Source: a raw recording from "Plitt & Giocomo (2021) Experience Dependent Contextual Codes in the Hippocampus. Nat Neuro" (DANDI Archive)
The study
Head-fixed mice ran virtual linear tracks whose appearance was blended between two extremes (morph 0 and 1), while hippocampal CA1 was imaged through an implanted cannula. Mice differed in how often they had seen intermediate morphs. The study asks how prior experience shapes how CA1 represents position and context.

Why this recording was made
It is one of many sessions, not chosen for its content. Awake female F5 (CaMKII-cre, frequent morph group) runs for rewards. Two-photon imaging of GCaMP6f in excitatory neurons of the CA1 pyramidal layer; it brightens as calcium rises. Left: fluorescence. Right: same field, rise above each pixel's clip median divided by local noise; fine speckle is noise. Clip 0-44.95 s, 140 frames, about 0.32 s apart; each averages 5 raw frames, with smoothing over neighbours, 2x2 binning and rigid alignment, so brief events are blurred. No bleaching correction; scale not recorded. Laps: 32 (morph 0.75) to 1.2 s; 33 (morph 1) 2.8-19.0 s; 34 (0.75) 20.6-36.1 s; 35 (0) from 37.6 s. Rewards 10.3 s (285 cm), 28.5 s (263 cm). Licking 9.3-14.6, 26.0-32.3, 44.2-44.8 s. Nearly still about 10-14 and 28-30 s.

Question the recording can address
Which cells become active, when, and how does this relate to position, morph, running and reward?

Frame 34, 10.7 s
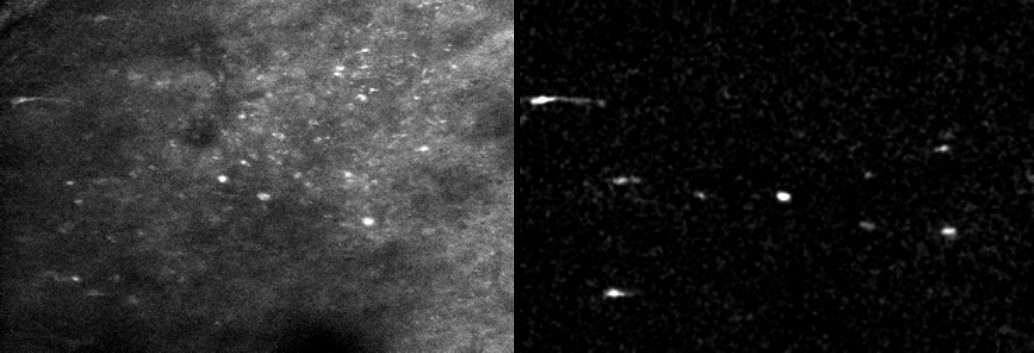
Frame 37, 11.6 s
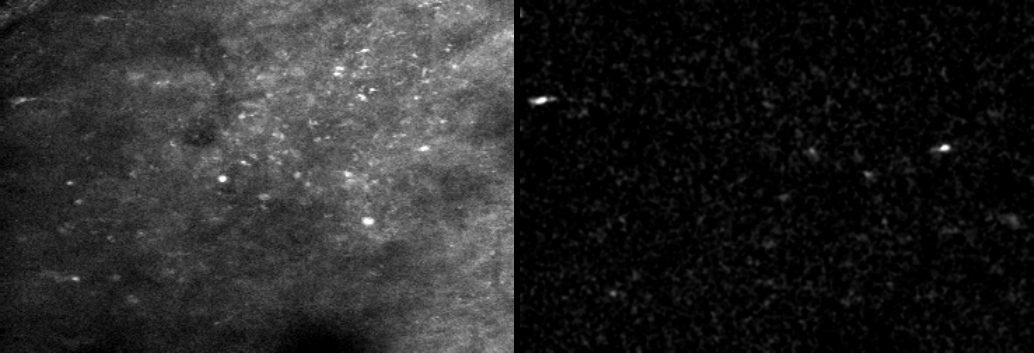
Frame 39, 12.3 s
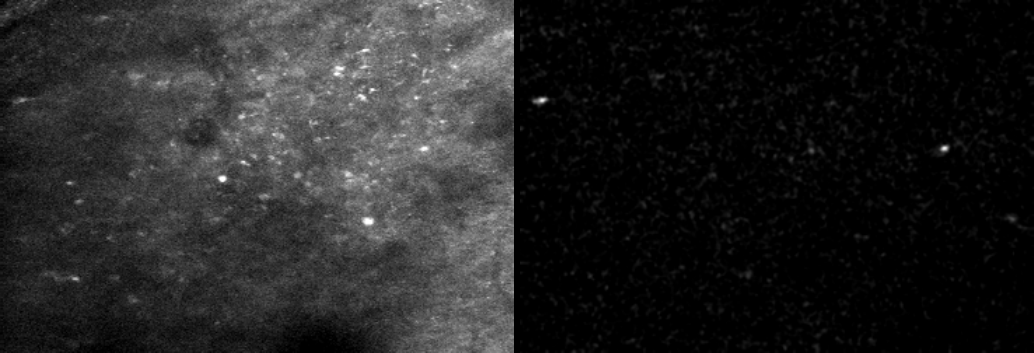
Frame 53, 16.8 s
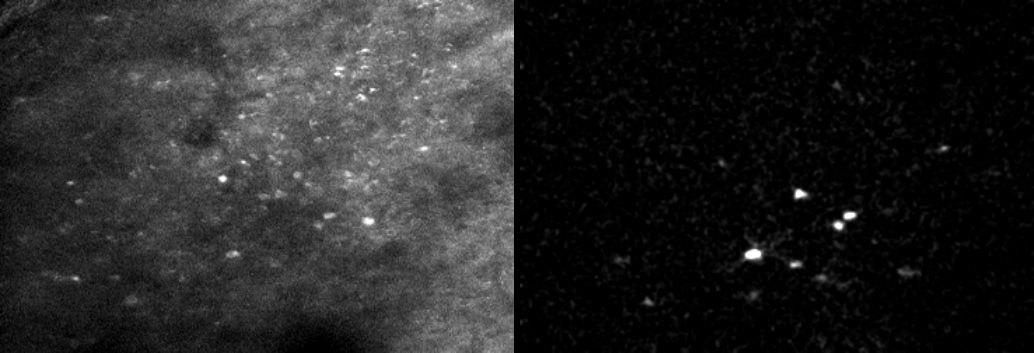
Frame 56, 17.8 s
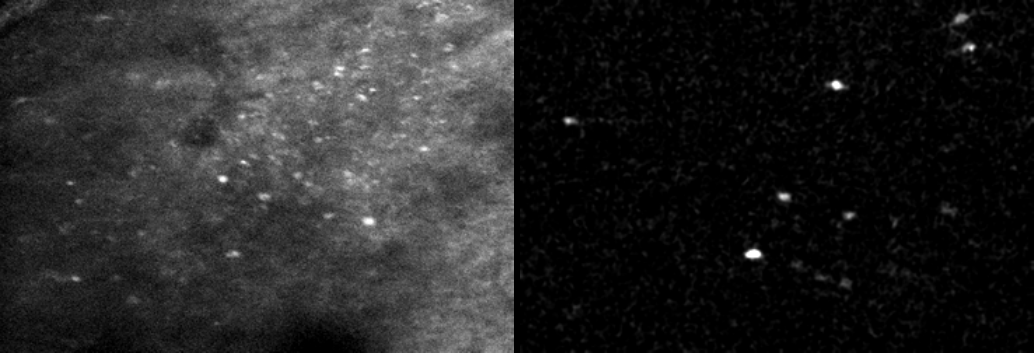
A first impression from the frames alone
Two cells that rise together before one reward separate at the next, when reward has moved. Seen: both are active around 10.0-10.7 s. In lap 34 the upper-right cell rises at about 28.1-28.5 s with reward, while the other is silent there and is strong at 33.0 s after F5 moves on. Reward was at 285 cm and then 263 cm. Known: reward-relative and track-relative CA1 cells have been reported elsewhere. Inference: these two may be one of each. Two rewards, slowing and licking leave this open.

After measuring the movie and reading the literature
Two known cell types around two rewards
While a mouse ran virtual tracks, one brain cell was bright at both of its reward stops and another lit up at similar track places in two laps, but two rewards only 22 cm apart cannot show what either cell follows, the pattern is no more than chance could give, and both kinds of cell are already known.

The tests that would separate track from reward (omitted rewards, unrewarded stops, distant rewards, repeated laps) cannot be run here, and those that could be run leave the interpretation undecided.

The first reader saw an upper-right cell and a recurring cell light together before one reward and separate at the next. Two upper-right somata are active near reward 2. Cell A flashed at 28.1 s but was silent at reward 1. Cell B was on from 9.4 to 12.6 s and from 28.1 to 31.0 s. The description therefore holds for 1 of 2 candidates, B, paired with C, the recurring cell. B is real: a ring-shaped soma with a process, unlike 124 static spots. It is not an approach cell; most of its main signal follows reward while the mouse stands still.

C may be a place cell. It fired near 277 cm in 2 of 2 laps that reached there; in lap 34 the mouse stopped short and C stayed dark until it ran on. Lap profiles match better by track (0.49) than by reward (0.25). Against this, only 4 of C's 7 events pair up, a 100 cm shift fits better, and its later field was silent in lap 32.

B was bright at 2 of 2 rewarded stops and ranks first of 76 cells, but after correcting for that choice p is 0.12-0.14, and 1 cell at both rewards is what chance predicts (1.4). It also had four small rises, three of them while running or slowing. Reward and full stops always coincided, so stopping, consumption and reward are inseparable.

At population level, track and reward alignment both exceed shuffle in this movie, because the rewards differ by only 22 cm. In 0 of 3 other movies did cells active at two rewards exceed chance, though that test also missed a same-place pair in R5. The same cells could not be followed: 0 of 2 F5 movies registered.

Averaging five frames and smoothing over neighbours blurs timing by about a second, so order around reward is uncertain, but it cannot create activity spells of 3 s or C's silence at reward 2. The median baseline of a 45 s excerpt and its two rewards could produce the apparent contrast by sampling alone. A single imaging plane leaves axial motion open.

The nearest opened paper, PMC12229899, already reports reward-following and track-bound CA1 cells in a similar task, with omissions and a model; PMC12229891 reports the same split on a treadmill. Nothing shown here is new. The source paper could not be opened.

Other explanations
B has no tie to reward beyond chance (about 20%): selection-corrected p 0.12-0.14, plus four small rises away from reward stops or after the first one. 
B has a broad field near 250-285 cm (about 20%): onsets near 273 and 254 cm are 20 cm apart and the morphs differ; against, it faded at 12-13 s while F5 still stood at 285 cm. 
B is reward-relative in the strict sense (about 15%): best lap-to-lap shift is 25 cm, close to the 22 cm reward shift, but r is only 0.47 and the shift is not distinguishable from chance. 
Slowing alone: at 43-45 s (about 9-20 cm/s, morph 0) B was below baseline (-11 grey levels), though its baseline had drifted down from about 35 s; at 24-27 s it rose only briefly. Full stops occurred only with reward, so stop and reward are inseparable. 
Licking: licks ran to 14.6 and 32.3 s and began at 26.0 s; B's main spells ended at 12.6 and 31.0 s and the second began at 28.1 s. Not a close match. 
C as reward cell: silent at reward 2. C as run-restart cell: fits 32.7 s, not 9.7 s or the restart at about 14 s. 
C and B coincide at reward 1 by chance: 10 of 76 cells were active there, so co-activity needs no explanation. 
Motion or focus: not supported in plane; axial motion not excluded.

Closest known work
Nearest, opened: PMC12229899 (Sosa, Plitt & Giocomo 2025). Same: CA1 two-photon imaging, 450 cm virtual tracks, moved reward; track-relative cells 21.4% of place cells, reward-relative about 16%, 'remap near reward' 4.8%; individual fields of one cell can remap independently; speed is top predictor for 21.3% of well-fit reward-relative cells. Differs: 11 mice, about 80 laps a session, three spaced reward zones, omissions and a model; here two rewarded laps, 22 cm, two morphs. Nothing is left as new except that the task changed morph and reward place from lap to lap, and that is untested. 
PMC12229891 (Qian, Li & Magee 2025), opened: space-referenced (24.4%) and goal-referenced (30.7%) place cells on a treadmill; excludes the post-reward stationary period in which B is active. 
PMC13400744 (Sartorato 2026), opened: CA1 place cells keep coding location in imposed immobility; silicon probes. 
PMC7023678 (Gauthier & Tank 2018): not in the open collection; known only as cited in PMC12229899.

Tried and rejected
Registering the two other F5 movies, with flips and rotations to 6 degrees: correlation 0.09 or less; halves of this movie gave a peak of 36 s.d. against about 4. 
Excess of cells active at both rewards: main 1 against 1.4 expected; rec_15970317 3 against 2.8; F2 21 against 22.3; R5 8, 7 and 11 against 10.2, 10.0 and 14.2. The two R5 rewards at the same 323 cm also gave no excess, so this test has no demonstrated positive and its negative is weak. 
Track alignment of the population between laps: 9 cells (B and C included) within 20 cm against 2.5 by shuffle in the main movie, but reward-shifted alignment also exceeded shuffle (6 against 2.1), because 22 cm is close to the tolerance; population correlation peaks broadly at 0-20 cm, best at 20 cm, which does not favour track over reward. Track alignment was also unremarkable in F2 laps 35-36 (27 against 24.4) and R5 (9 against 9.8). With a 117 cm reward shift in rec_15970317: reward-aligned 4 against 3.2, p 0.39; track-aligned 6 against 2.5, p 0.025. 
At 386-450 cm, lap 32 shared 1 active cell with lap 34 and 2 with lap 33; laps 33 and 34 shared 4 against 1.2 expected. 
Uncorrected circular shift for B, 1 of 140: dropped in favour of the corrected test. 
PMC6274228 was a wrong id.

